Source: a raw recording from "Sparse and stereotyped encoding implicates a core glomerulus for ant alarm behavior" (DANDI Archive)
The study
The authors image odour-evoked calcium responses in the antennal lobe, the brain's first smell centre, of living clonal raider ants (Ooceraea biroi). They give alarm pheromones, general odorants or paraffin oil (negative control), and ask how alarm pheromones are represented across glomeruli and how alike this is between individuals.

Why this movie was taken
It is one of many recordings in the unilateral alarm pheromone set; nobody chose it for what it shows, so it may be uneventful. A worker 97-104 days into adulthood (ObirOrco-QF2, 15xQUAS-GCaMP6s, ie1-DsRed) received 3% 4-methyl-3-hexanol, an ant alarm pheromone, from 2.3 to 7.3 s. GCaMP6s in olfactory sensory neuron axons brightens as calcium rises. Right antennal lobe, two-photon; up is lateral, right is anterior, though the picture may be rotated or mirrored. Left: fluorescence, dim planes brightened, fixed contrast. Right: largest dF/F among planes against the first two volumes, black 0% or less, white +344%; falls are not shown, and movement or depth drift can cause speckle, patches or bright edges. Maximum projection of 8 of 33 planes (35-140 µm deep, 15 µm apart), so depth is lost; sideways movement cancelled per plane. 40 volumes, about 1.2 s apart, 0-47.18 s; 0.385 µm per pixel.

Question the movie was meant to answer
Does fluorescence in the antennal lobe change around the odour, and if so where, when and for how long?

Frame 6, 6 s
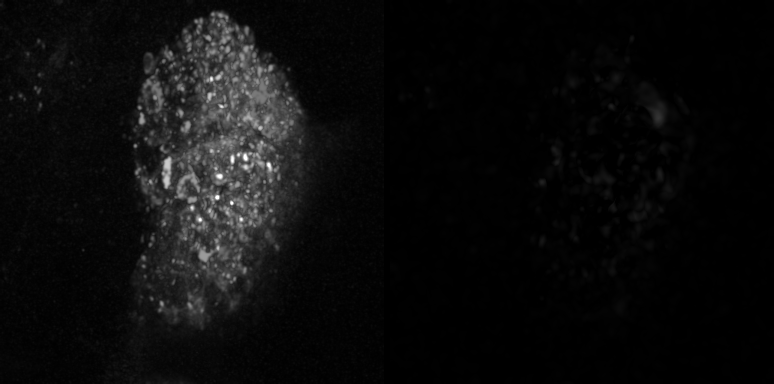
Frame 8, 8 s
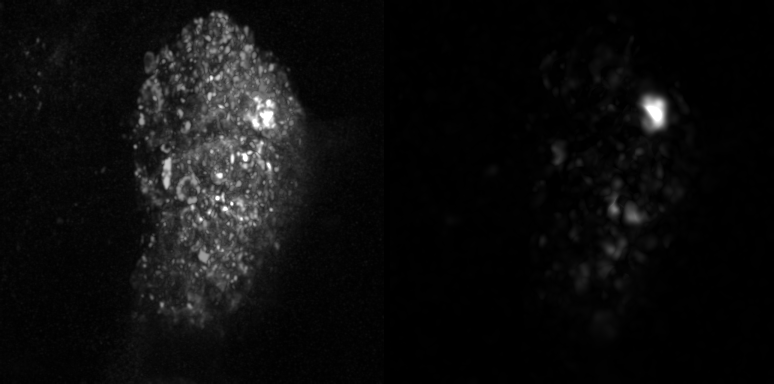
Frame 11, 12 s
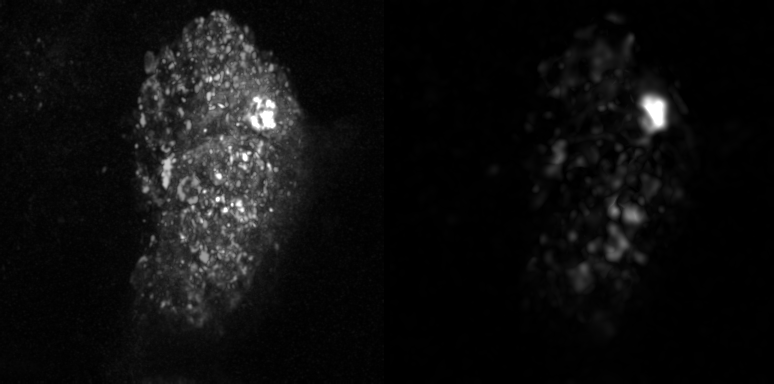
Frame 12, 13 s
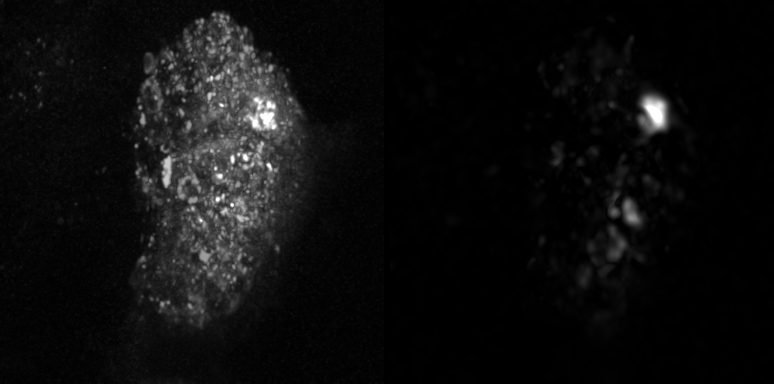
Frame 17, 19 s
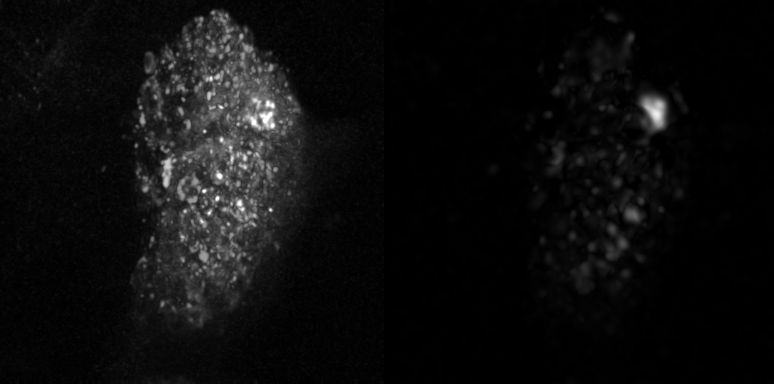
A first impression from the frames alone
Sensory-axon calcium outlasts a five-second alarm-pheromone pulse by roughly half a minute. Seen: the patch appears by 6 s, saturates by 8 s, then dims in place without rebound and is still recognisable at 36-42 s. The raw fluorescence also brightens there, so the main response is not only a dF/F artefact. Known: GCaMP6s decay alone should be shorter than this. Inference: residual odour, prolonged receptor current or firing, or slow clearance of calcium from the terminals keeps it high. A lasting input could help keep an alarm state going after a brief puff, but this movie cannot show that. Clipping hides the peak, and drift blurs the end.

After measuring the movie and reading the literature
Ant scent-nerve calcium fades slowly after brief odour
After a five-second puff of an ant alarm scent, calcium in the scent-nerve endings of one small brain spot peaks a few seconds after the puff and fades over roughly half a minute; this repeats in 4 of 4 recordings at that dose, but a second scent gives an equally long tail elsewhere, and lingering odour or slow calcium clearance could explain it.

The long tail is real. It is seen in 4 of 4 recordings of 3% 4-methyl-3-hexanol, from three ants. In the main movie calcium in the patch starts to rise at about 6 s, peaks at about 10-11 s and fades in place without rebound, halving at 25-27 s and reaching 15% at about 40 s. Raw fluorescence follows the same course while the rest of the lobe dims.

Could the processing have made it? Clipping hides the peak, but the mostly unclipped rim still halves only at 23 s. The projection discards depth, and late drift raises speckle until the patch is lost among control spots at 41-42 s, so the last seconds are weak. The main tail is not a projection or baseline artefact: the same place is silent to 4-methyl-3-heptanone in the same ant. The 12% movie drifts and shows the patch in dF/F only; it is not clean support.

The tail is not special to the patch. Another glomerulus in the same ant, given the ketone, halves at 28-29 s. Oil and general odorants were not on offer, so whether every odour through this line does this is untested.

The cause is untested too: there is no odour measurement at the antenna and no electrical recording. Two ordinary causes fit. Odour may linger: moth work traced earlier sustained pheromone responses to adsorption in tubing, although some sustained activity remained with a better device. Terminal calcium may clear slowly: in flies, strong odour gives sustained presynaptic GCaMP6f signals while terminal voltage is sharp, and 5 s odours give terminal calcium lasting about 40-90 s. Indicator kinetics alone are unlikely, since sites in one volume halve from 13 to 26 s.

A glomerulus-specific decay time would be the interesting reading. I tested it across two trials in one ant. Over 15 sites the half-decay times agree (rho 0.70), but these include overlapping neighbours of the patch; over the 8 independent distant sites they do not significantly (rho 0.31, p=0.46), and larger responses tend to last longer. It is therefore not established, and an earlier draft's claim to that effect is withdrawn.

The source paper could not be opened and may plot this response. A follow-up from the same group sums responses over frames 6-40 and, by its captions, plots such time courses. This is a known kind of result; only the numbers for this alcohol in this glomerulus are possibly new. No claim about a lasting alarm state is supported. A photoionisation trace with spike recordings would decide.

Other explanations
(1) Prolonged receptor current or firing intrinsic to particular neurons, about 15% as the main cause: for, half-decay differs between sites and two trials in one ant agree over all 15 measurable sites (rho 0.70, p=0.004, median difference 1.1 s); against, those sites include overlapping neighbours of the patch, and for the 8 sites at least 40 px away agreement is rho 0.31, p=0.46, maximum difference 6.5 s (9 with the patch: rho 0.48, p=0.19), so per-glomerulus decay is NOT established. Larger responses also tend to last longer (all 15: rho 0.53, p=0.04; far 8: 0.31, p=0.46), which favours saturation. (2) GCaMP6s kinetics alone, under 5%: established indicator decay is a few seconds at most, and sites differ by about 10 s; saturation could still stretch the plateau. (3) Drift or dF/F artefact, under 3% for the main tail: the patch brightens in raw fluorescence, in place, in all four 3% recordings, and is silent to the ketone at the same spot; drift does affect the last seconds, ant B and the 12% movie. (4) Clipping: hides the peak only.

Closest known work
Nearest: PMC4994068 (opened). Same: OSN axon-terminal GCaMP signal outlasts a strong odour pulse. Differs: fly, ethyl butyrate, 1 s pulse, scored 1.5 s after the pulse, with voltage imaging and PID. PMC3226658 (opened): 5 s odour, Drosophila OSN terminals, calcium response durations about 40-90 s, with a store-dependent second component; aequorin, not GCaMP. PMC11265976 (opened): same lab, species and line, full time courses, but not 4-methyl-3-hexanol. PMC11449909 (opened): earlier sustained moth ORN responses attributed to tubing adsorption, with some sustained activity remaining. PMC3499765 (opened, excerpts): Drosophila OSN dynamics by receptor type. Left as new: only the numbers for 4-methyl-3-hexanol in this ant glomerulus, and these may be in the unopened source paper.

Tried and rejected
Repeated frames: none. Sideways shift: none. Lobe-wide brightening: rejected, the rest dims. Clipping as the cause: rejected by the rim. My own earlier claim that decay times repeat per glomerulus: withdrawn, because it rested on chosen sites (26.6/26.6 s and 18.1/18.1 s) while others in the same table differ (site A 26.6/23.0, C 25.4/30.2, D 13.3/16.9 s) and the fuller test fails on independent sites. Amplitude versus half-decay per movie: rho 0.47 (p=0.17), 0.45 (p=0.12), ant C 0.72 (p=0.04, overlapping sites), ketone 0.63 (p=0.37, 4 sites); ant B -0.21 discarded because half its peaks are one-volume movement artefacts. Dose comparison 12% against 3%: not used, drift and clipping. Hill washout fit: too flexible to decide.

